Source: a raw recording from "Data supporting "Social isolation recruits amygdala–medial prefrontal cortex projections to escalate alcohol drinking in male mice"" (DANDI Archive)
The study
The authors image neurons in the basolateral amygdala or medial prefrontal cortex of male mice, before or during social isolation, in a cued drinking task or a resident-intruder task. They ask how isolation and the amygdala-prefrontal pathway affect alcohol drinking and responses to alcohol and social contact.

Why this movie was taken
It is one of many resident-intruder recordings, made before and after 14 days of isolation, with and without optogenetic stimulation of amygdala terminals. Here, freely moving C57BL/6J male M1-1 is in its home cage after isolation, on a no-stimulation day. An unfamiliar juvenile was added roughly 70 s before the clip and is present throughout; contact times are not stored, and behaviour is not shown. Prelimbic cortex is imaged by one-photon miniscope through a GRIN lens; GCaMP7f brightens when neurons are active. Left: background-filtered fluorescence, fixed contrast. Right: rise above each pixel's 25th percentile in this clip (a difference, not dF/F). The clip runs 0-59.7 s, 200 frames about 0.3 s apart, each averaging 3 raw frames. No motion or bleaching correction was added; spatial scale is unrecorded; orientation may be rotated or mirrored. The excerpt was not chosen for its content and may be uneventful.

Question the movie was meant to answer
Does prefrontal activity change while the isolated mouse is with a juvenile, and if so, where and when?

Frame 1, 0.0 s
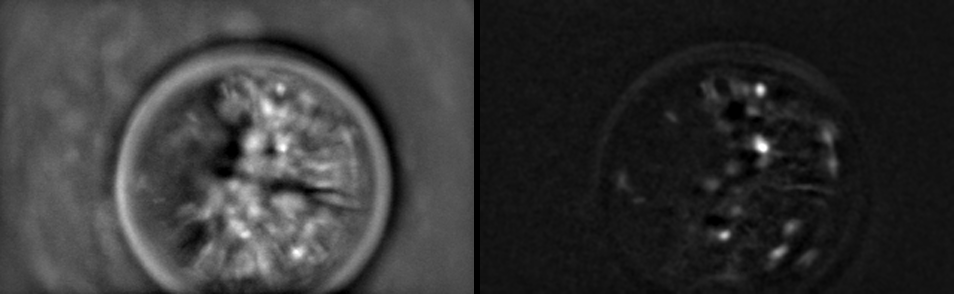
Prelimbic neurons in this isolated male are already active in a sparse, scattered way about 70 s after the juvenile arrived, so the clip opens inside the encounter with no pre-contact baseline. Prelimbic cortex combines recurrently connected pyramidal cells, held sparse by local interneurons, with input from the basolateral amygdala that carries emotional and social salience. When a neuron fires a burst, calcium enters through voltage-gated channels and GCaMP7f brightens within a fraction of a second, then dims more slowly as calcium is cleared, so each flash is a smoothed record of recent spiking.

Labelled cells fill roughly two-thirds of the lens face; the remaining side is dim, probably from poor expression or focus. Dark branching bands between the cells are probably blood vessels absorbing light. In the difference view, one compact soma-sized source just above the central vessel, beside a small round dark spot that is probably a vessel seen end-on, stands far above its own low level, a second lies near the lens margin, and several weaker ones are dispersed on the opposite side, while most labelled tissue stays near baseline. That fits a small subset of cells with raised calcium rather than a population-wide surge. Thin streaks and light-dark pairs along vessels more likely reflect slight brain movement. Whether these cells respond to the juvenile cannot be told yet.

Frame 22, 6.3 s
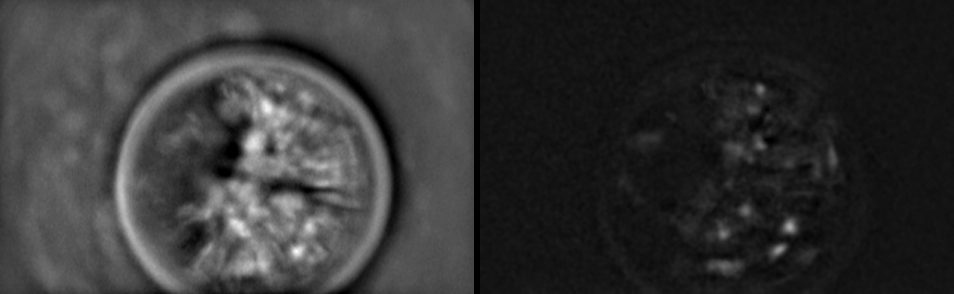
Activity is passing from one small set of prelimbic neurons to another while the overall level stays sparse. The dominant soma above the central vessel is held at the display ceiling for about a second, then loses calcium slowly: it is still at about half the ceiling at 5 s and about a third at 6.3 s. That is slower than GCaMP7f usually decays after a brief burst, so its firing probably tapered off rather than stopped abruptly. The smaller soma near the upper margin dims too.

Meanwhile, a diffuse source near the fading cell rises from about 2-3 s, and a broad patch appears on the dim side of the lens. The patch probably comes from out-of-focus cells or neuropil, so that side is not wholly unlabelled. Near the opposite margin, another source emerges by 4 s, and a soma appears around 5-6 s as its neighbours stay active.

At 6.3 s, vessel-edge streaks and dark spots weaken together, suggesting slight brain movement that may exaggerate the last step. This turnover could reflect social contact, movement or ongoing network activity.

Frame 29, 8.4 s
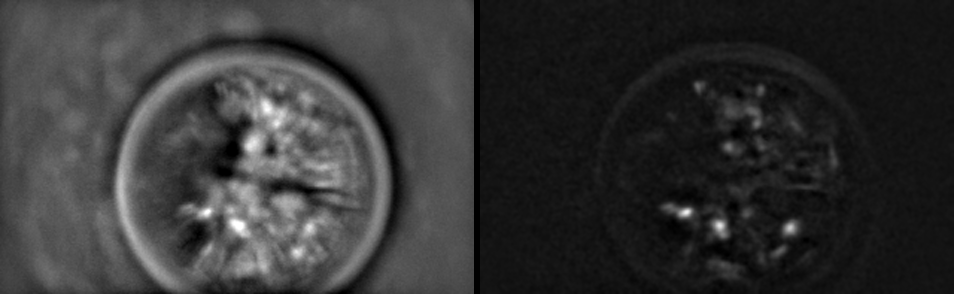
Prelimbic activity is shifting again, and two sources near the edge of the labelled tissue now lead it. One, an elongated pair of spots bordering the dim side, is barely detectable at 7.2 s, clear by 7.8 s and still climbing at 8.4 s. Nearby, a two-lobed source strengthens gradually from about 6.9 s, mainly in one lobe, so it is probably two touching cells or a soma with its process. Sustained climbs like these suggest calcium entering over repeated spikes faster than it is cleared.

A compact soma farther along holds nearly steady, implying continued firing, while its elongated neighbour and a more central cell fade. Neighbours therefore follow separate time courses, arguing against a shared surge.

The lens rim and vessel streaks strengthen together by 7.8 s, indicating image displacement. The brightening beside the vessel junction at that step is therefore uncertain, but the border pair keeps rising afterward. Without contact times, these rises cannot be tied to the juvenile.

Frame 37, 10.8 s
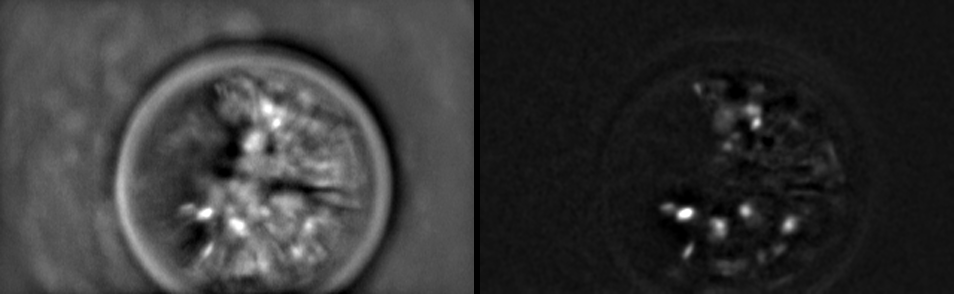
Prelimbic activity is widening: new neurons join while most of those already active keep their calcium raised, so more cells are now active together. A round soma between the two-lobed source and the steady compact soma climbs from barely visible at 8.4 s to clear by 9.9 s and is still rising at 10.8 s, consistent with sustained firing. The inner member of the border pair reaches the display ceiling by about 9.3 s, hiding any further rise. Its weaker partner rises in step with it and starts to dim by about 10.5 s, so they could be one cell with its process or two neighbours active together; the brightness difference alone cannot separate them. A slender source toward the lower margin also strengthens.

Around the vessel junction, one source peaks near 9.3 s and fades, while a cluster farther up rises and holds. A small soma beside that cluster brightens at 10.5-10.8 s, but dark spots deepen nearby, so movement may contribute. These staggered onsets fit gradual recruitment, perhaps through shared input or recurrent excitation, rather than one synchronous response to the juvenile.

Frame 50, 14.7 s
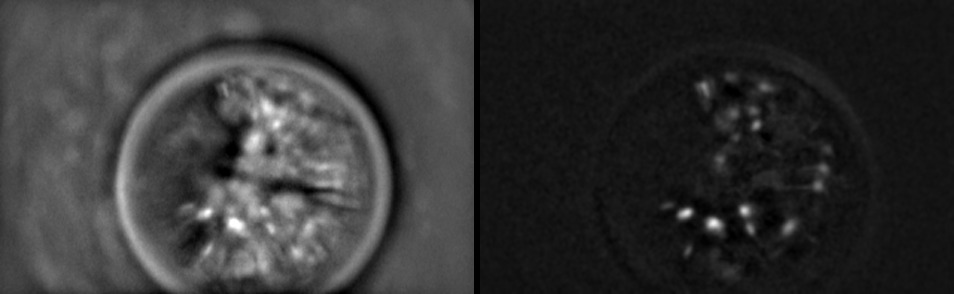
Prelimbic activity is being handed on again: the neurons that led a few seconds ago are losing calcium as close neighbours take over. The dominant border cell comes down from the display ceiling from about 13 s, and the cluster above the vessel junction fades too, so their firing has probably slackened. Beside the round soma, a small neighbour appears at 11.1 s, peaks by about 12.3 s and falls to half over the next two to three seconds. That is slow for GCaMP7f after one brief burst, so its firing probably tapered off, or strong calcium buffering stretches the signal. The round soma stays bright.

The two-lobed source weakens slightly, then a third source brightens against it from about 12.9 s, on the side away from its weaker lobe. Nearby cells do not shift with it, which favours a separate, touching neuron over movement. Three small sources near the junction also peak at different times.

New spots arise near the far margin from about 12 s, but vessel-edge streaks around them leave a movement contribution possible. The earlier widening has thus become local turnover, with no population-wide response evident.

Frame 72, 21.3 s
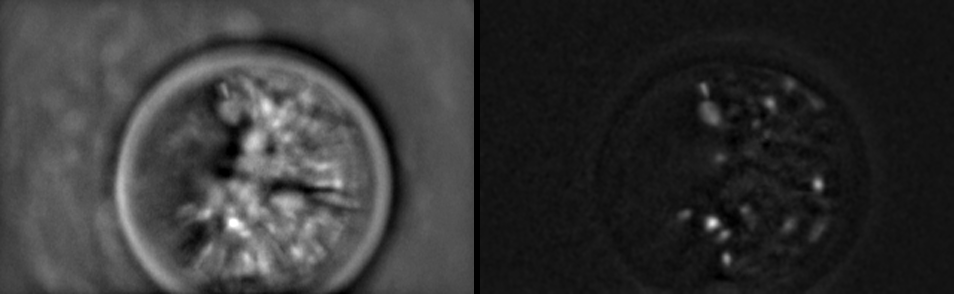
Prelimbic activity stays sparse but is redistributed again, with a few neurons carrying strong, prolonged calcium rises while earlier leaders quiet. The neuron that joined the two-lobed source surges to the display ceiling by about 15.0-15.3 s, before brain movement disturbs the vessel edges near 15.9 s, and stays there until nearly 20 s, so the rise is probably sustained firing. It declines slowly to 21.3 s. On its far side, a compact source rises from about 17.4 s and is a separate spot by 18.0 s. It lies where a source was already bright at 0 s and then faded, and where the weaker lobe was, so it is probably that neuron firing again, and at least three adjacent neurons make up this group.

The border pair and round soma fade meanwhile. A compact source at the vessel's far end climbs by 16.8 s, peaks near 18 s, then dims; its smooth course through the changing streaks favours a neuron over movement alone. A soma among the upper cells peaks near 19.2 s, and another near the lower margin appears by 18.0 s and persists. A broad oval source near the upper margin builds by 19.2 s and holds, probably a defocused cell or neuropil. These separate time courses still show no population-wide response to the juvenile.

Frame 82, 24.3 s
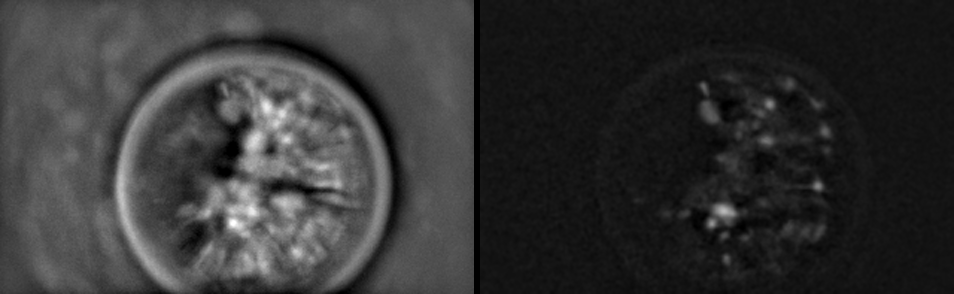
Prelimbic activity is passing between neighbours again, and by the end it is spread over more, mostly weaker, sources. The neuron that surged at 15 s keeps losing calcium, and the smaller neuron that reappeared beside it at 18 s fades too. Right beside them, toward the vessel junction, a broader source appears by 23.4 s and becomes the strongest by 24.3 s. It grows while the adjacent cells dim, so it is probably separate: one neuron or several overlapping ones, with surrounding haze suggesting out-of-focus cells or neuropil.

Among the upper cells, a source emerges by 21.9 s, peaks around 23.4-23.7 s and then weakens, consistent with a short run of spikes followed by calcium clearance. A neighbour of the steady upper soma brightens briefly at 22.8 s. Weak spots also gather near the far margin, but vessel streaks there make movement a possible contributor. The oval source holds nearly constant, so its rise is prolonged. These staggered onsets again suggest local recruitment, whose link to the juvenile remains unknown.

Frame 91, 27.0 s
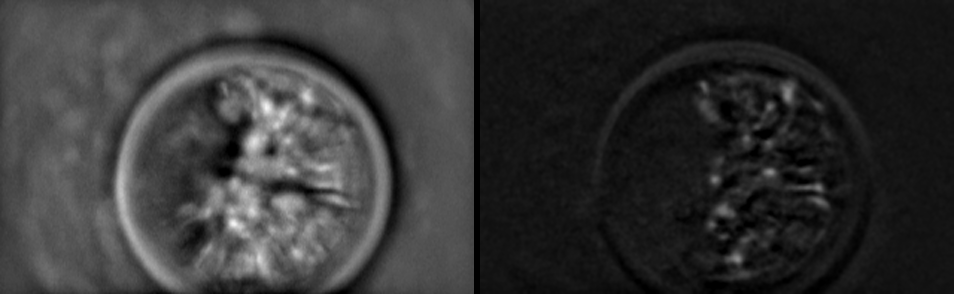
Prelimbic activity keeps turning over locally. The broad source beside the two-lobed pair loses calcium slowly from 24.6 s, so its firing has probably slackened, while a compact soma just above it emerges by 25.2 s, is clear by 25.8 s and stays raised. In the upper group, one central soma fades within a second, as expected when calcium clears after a short burst. Nearer the lens margin, another source strengthens and broadens from about 25.2 s through 26.4 s, suggesting sustained firing or a neighbour joining it. An elongated source beside the soma at the vessel's far end also appears by 25.8 s, before the larger disturbance, though its position along the vessel leaves movement possible.

The dense pattern at 27.0 s is probably brain or lens movement rather than a population response: light-dark pairs line the vessels and the rim shifts with them. New spots and the oval source's dimming at that moment are therefore unreliable, and no juvenile-related response can be inferred.

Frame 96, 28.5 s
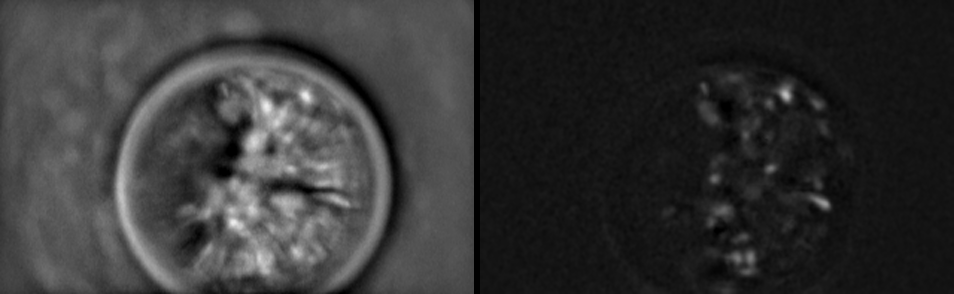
Prelimbic activity returns to a sparse set of raised cells as the brain or lens settles. The fine light-dark pattern, vessel streaks and rim signal fade together by about 27.9 s, far too uniformly for many neurons clearing calcium independently, which supports reading the 27.0 s pattern as movement.

Several sources outlast it. The source near the upper lens margin stays strong and concentrates into a compact core, consistent with one neuron still firing, and the oval source remains raised, so its earlier dimming was probably displacement. The elongated source at the vessel's far end brightens through 28.5 s while its neighbouring soma and the streaks weaken, making real calcium entry more likely, although a small residual shift remains possible. Near the lower margin, a tight cluster emerges by 27.6 s and persists, probably several adjacent cells active together.

A diffuse patch by the vessel junction appears around 27.6-27.9 s, then fades. Activity therefore remains local, with no population-wide response evident.

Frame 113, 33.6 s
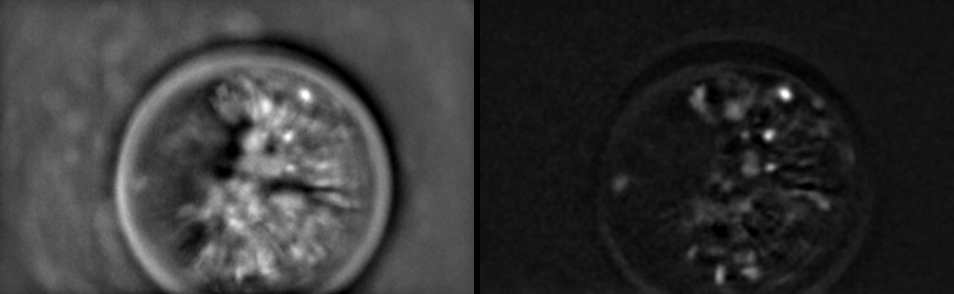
Prelimbic activity stays sparse, but a fresh burst in one neuron is followed by staggered activity in its neighbours. A compact soma just above the central vessel jumps from faint at 28.5 s to very bright by 29.4 s. Vessel streaks accompany that jump, yet the soma stays bright at 30.3 s after they weaken, so firing is the better explanation. It then dims over about three seconds, probably as spiking slackens and calcium is cleared. Beside it, a broader, softer source builds from 31.2 s to 32.7 s, probably a deeper cell or neuropil.

On the dim side, an isolated source emerges by 30.3 s and remains raised, further evidence that this side contains active labelled tissue. The upper-margin neuron stays strongly active, while the elongated source at the vessel's far end fades.

At 33.6 s, another compact soma above the centre brightens, but returning vessel streaks and rim signal leave its size uncertain. These separate onsets suggest local recruitment; none can be assigned to the juvenile.

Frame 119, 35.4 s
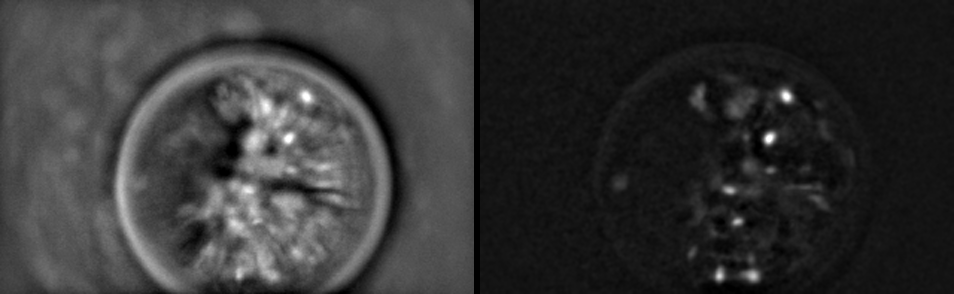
Prelimbic neurons are being recruited one after another while the brain settles, so these rises are easier to trust than those at 33.6 s. The compact soma above the centre keeps climbing to the display ceiling by about 34.5-34.8 s and stays there as vessel streaks weaken. This settles the earlier doubt in favour of sustained firing.

Near the vessel junction, a small source appears at 33.9 s, is clear by 34.2 s and levels off. A second soma, farther toward the lower margin, follows at about 34.5 s and is strong by 35.1 s. Two sources at the lower margin also strengthen into compact spots, probably separate neurons from the earlier cluster.

Meanwhile, the soma that burst at 29.4 s and its broad neighbour keep losing calcium, and the isolated dim-side source weakens. The upper-margin neuron stays at the ceiling, which could hide further change. Staggered onsets again suggest selective recruitment, with no demonstrable link to the juvenile.

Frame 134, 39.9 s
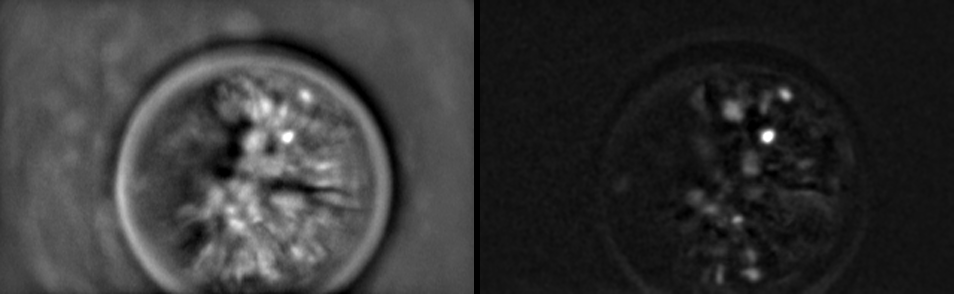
Prelimbic activity shifts from brief, compact bursts toward slower, softer rises around the vessel junction, while one neuron above the centre stays at the display ceiling throughout, consistent with sustained firing. The small junction soma loses calcium from 36.0 s and is nearly gone by 39.0 s. The soma toward the lower margin also dims until 37.8 s, but brightens again by 38.4 s, probably because it fired a second burst.

Between these cells and the bright soma, a broad source strengthens by 36.9 s and holds for about two seconds. A second one below it peaks near 37.8 s and fades, and a third, bordering the dim side, appears by 37.8 s and weakens by 39.9 s. Their soft outlines suggest deeper cells or neuropil.

The upper-margin neuron finally dims. At 39.9 s a rounder patch stands out near the oval source, but the vessel edge and rim change together, so movement may contribute. Turnover remains local, with no population-wide response.

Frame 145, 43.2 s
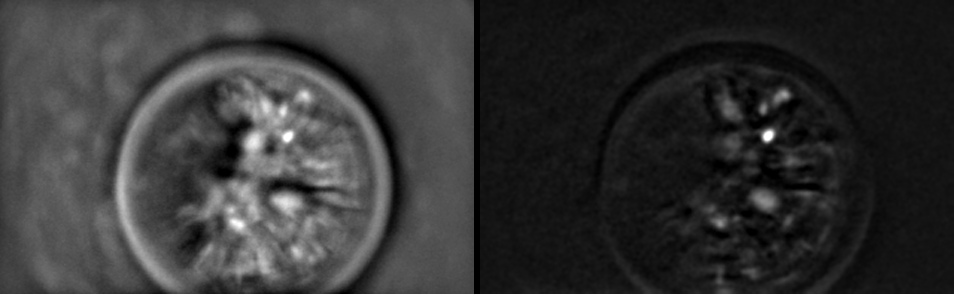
Prelimbic activity is handed on again around the vessel junction, while the soma above the centre stays at the display ceiling, consistent with continued firing. The soma toward the lower margin that rebrightened at 38.4 s loses calcium by 41.4 s as a close neighbour appears at 40.5 s, takes the lead by 41.1 s and stays raised.

The broad source between these cells and the bright soma fades from about 41.1 s. A diffuse band crosses just below it at 41.4 s, then an oval source beside the central vessel strengthens through 43.2 s. Its breadth suggests a deeper cell or overlapping cells and neuropil; vessel streaks deepen too, so movement may inflate the rise.

Near the upper margin, a small soma becomes clear by 40.5 s and holds for about two seconds. The rounder patch seen at 39.9 s persists while the rim is quiet, favouring real activity. Recruitment remains local, with no demonstrable link to the juvenile.

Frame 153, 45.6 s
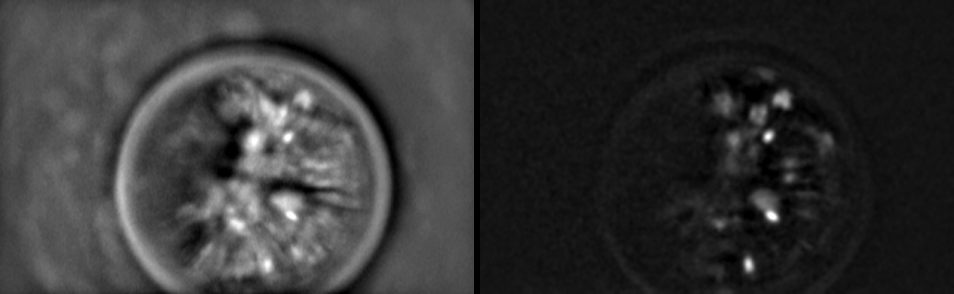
Many prelimbic neurons brighten within about two seconds, the densest run of new rises so far, so recruitment is briefly broader than usual though still far from population-wide. A compact soma emerges at the edge of the oval source beside the central vessel at 44.1 s and climbs to near the display ceiling by 45.6 s. Near the lower margin, well away from it, a second soma follows within about 0.2 s. The softer oval barely changes, so the first is probably a sharply focused neuron lying against deeper cells or neuropil.

They are not alone. Two sources beside the central vessel toward the far margin rise one after the other, near 43.2 and 44.2 s. Next to the fading upper-margin neuron, one new source peaks at 44.7 s and another starts climbing from 43.8 s, and a small upper soma gains an active neighbour from about 44.1 s. The brain is displaced more than usual here, but these sources remain at the quiet moment around 44 s, which favours firing. Their near-matching onsets could reflect shared input, a change in the animal's movement, or coincidence; none can be tied to the juvenile. The long-active soma above the centre dims slightly as its firing slackens.

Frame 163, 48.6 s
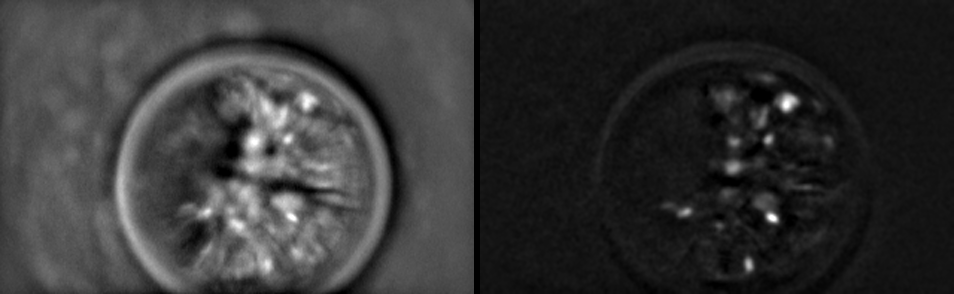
Prelimbic activity is handed on once more, this time from the long-active soma above the centre to neurons near the vessel junction, the dim-side border and the upper margin. That soma drops below the display ceiling and dims steadily to about half of it by 48.6 s, so its prolonged firing has probably slackened.

Near the junction, one round source brightens by 46.2-46.5 s and then weakens, while a second just below it keeps building until about 47.7 s. Their different peaks suggest two neurons. The border pair that led near 9-13 s fires again: both members rise in step from 45.6 s, peak near 47 s and fade slowly, with calcium in the inner one taking about three seconds to halve. A repeat of the same paired rise suggests one cell with its process or two neurons that share input. At the upper margin, a strong compact core builds beside the neuron that was bright from 26 s, which itself barely changes, so this is a second neuron joining rather than the first one firing harder.

These rises persist while the rim and vessels are quiet at 47.1-48.0 s, favouring real activity; movement returns at 48.6 s. Recruitment remains selective, with no demonstrable link to the juvenile.

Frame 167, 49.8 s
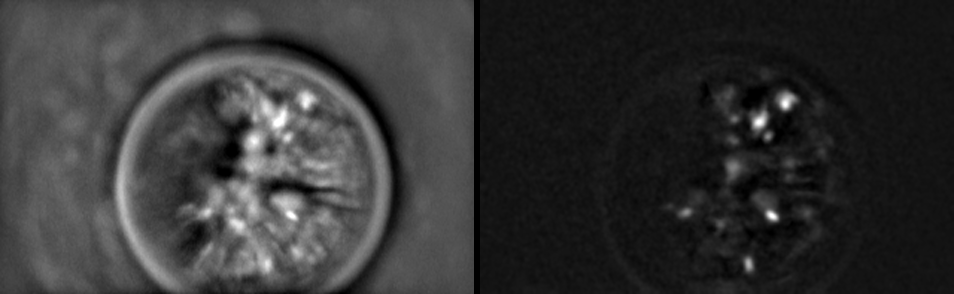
A neuron among the upper cells begins firing strongly while most other active cells merely hold or lose calcium. Between the upper-margin sources and the shrunken remnant of the long-active soma above the centre, a faint forked source brightens from about 49.2 s, is clear by 49.5 s and nears the display ceiling at 49.8 s. The gain concentrates in a compact core where the two limbs meet. The core lies where a small soma flashed at 10.5-11.1 s, while one limb had already brightened on its own at about 45-46 s, so this is probably a soma firing again among dimmer overlapping cells, although processes of one cell are not excluded. A rise over several steps suggests calcium accumulating across a run of spikes. It starts before the rim and vessel streaks change at 49.8 s, so real firing is likely, though that shift may inflate the last step.

The long-active soma keeps dimming, while the upper-margin sources and the pair that rose together by 45.6 s stay active. Near the junction, the lower source's broadening at 49.8 s coincides with the shift and is uncertain. Recruitment remains local, with no demonstrable link to the juvenile.

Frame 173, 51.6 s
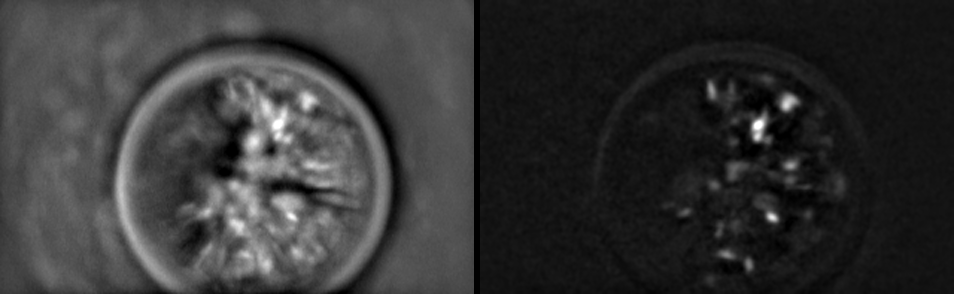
Activity in prelimbic cortex spreads to additional neurons while the forked upper source keeps firing. Its core stays at the display ceiling, and from about 50.4-51.0 s a small spot just below it strengthens while the long-active soma beside it goes on fading. Opposite changes side by side suggest a separate neighbour, though a shift could contribute.

The two neighbouring spots beside the central vessel, toward the far margin, brighten again after their rises near 43-45 s. This time they climb together from about 49.8 s and peak within 0.3 s of each other near 51.0 s; the lower then fades more. They strengthen as the vessel streaks weaken, so they are probably two neurons firing, perhaps on shared input. At the dim-side border near the vessel junction, a soma flares weakly at 50.7-51.3 s. The lower-margin neuron gains a neighbour by 51.0 s, while the border pair and the soma beside the central vessel lose calcium.

A narrow source near the upper margin brightens from 51.0 s, but the rim strengthens with it, so movement may inflate it. Recruitment remains selective, with no demonstrable link to the juvenile.

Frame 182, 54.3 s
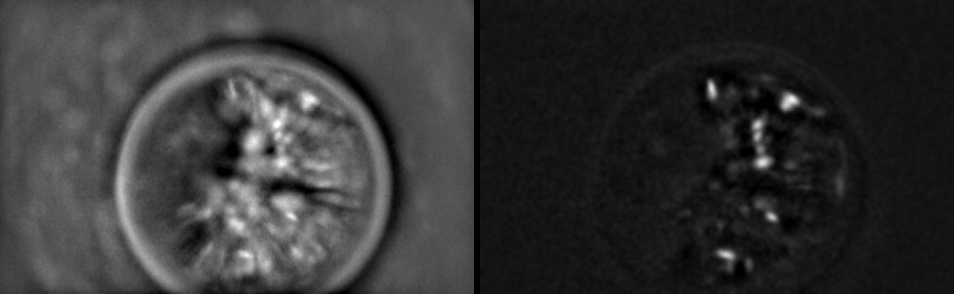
Prelimbic activity moves along a short chain of sources from the forked upper source toward the central vessel. As the forked source's core loses calcium from about 52.5 s, the spot below it stays bright, a third emerges by about 52.5 s, and a broader soma at the chain's vessel end appears at 53.4 s and dominates by 54.3 s. Those last two rises begin while the rim is quiet, which favours firing. Counting from the core's own rise at about 49.4 s, each source reaches half its peak roughly 1.4-1.7 s after the one before. Separate cores and delays this long fit neighbouring neurons recruited in turn rather than one spike spreading through a single cell, which would take milliseconds. They are also far too long for one synaptic step, so a slowly shifting shared input, gradual network build-up or chance is likelier than each neuron directly firing the next.

Elsewhere, the narrow upper-margin source strengthens and persists as the rim fades, so its earlier rise was probably real. One lower-margin neuron brightens, while the pair beside the central vessel, the broad junction source and the border pair lose calcium. Turnover remains local, with no demonstrable link to the juvenile.

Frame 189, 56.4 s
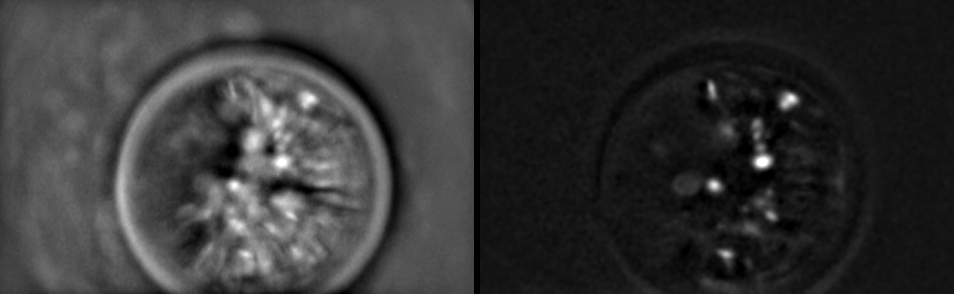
Prelimbic activity now concentrates in two compact neurons on either side of the vessel junction. The soma at the vessel end of the chain reaches the display ceiling by about 55.2 s and stays there, while the three sources above it slowly lose calcium. This divergence strengthens the case for separate neurons.

At the dim-side border, the soma that flared weakly near 51 s is faint at 54.6 s, clear by 55.2 s and peaks at 55.8 s before easing slightly. Vessel streaks deepen at 54.6 s, but the soma keeps brightening after they weaken, so it is probably firing a second, stronger burst. A larger, dim oval beside it rises in step, probably a defocused neighbour sharing its input, or scattered light from the same cell.

Among the upper-margin sources, the lead passes to a third core beside the other two, which climbs until about 55.8 s. A diffuse source beside the chain also brightens and persists, perhaps deeper cells or neuropil, while the nearest lower-margin neuron dims. A soft patch just above that neuron appears by 55.8 s, though the rim shift at 56.4 s limits confidence in its latest shape. Recruitment remains selective, with no demonstrable link to the juvenile.

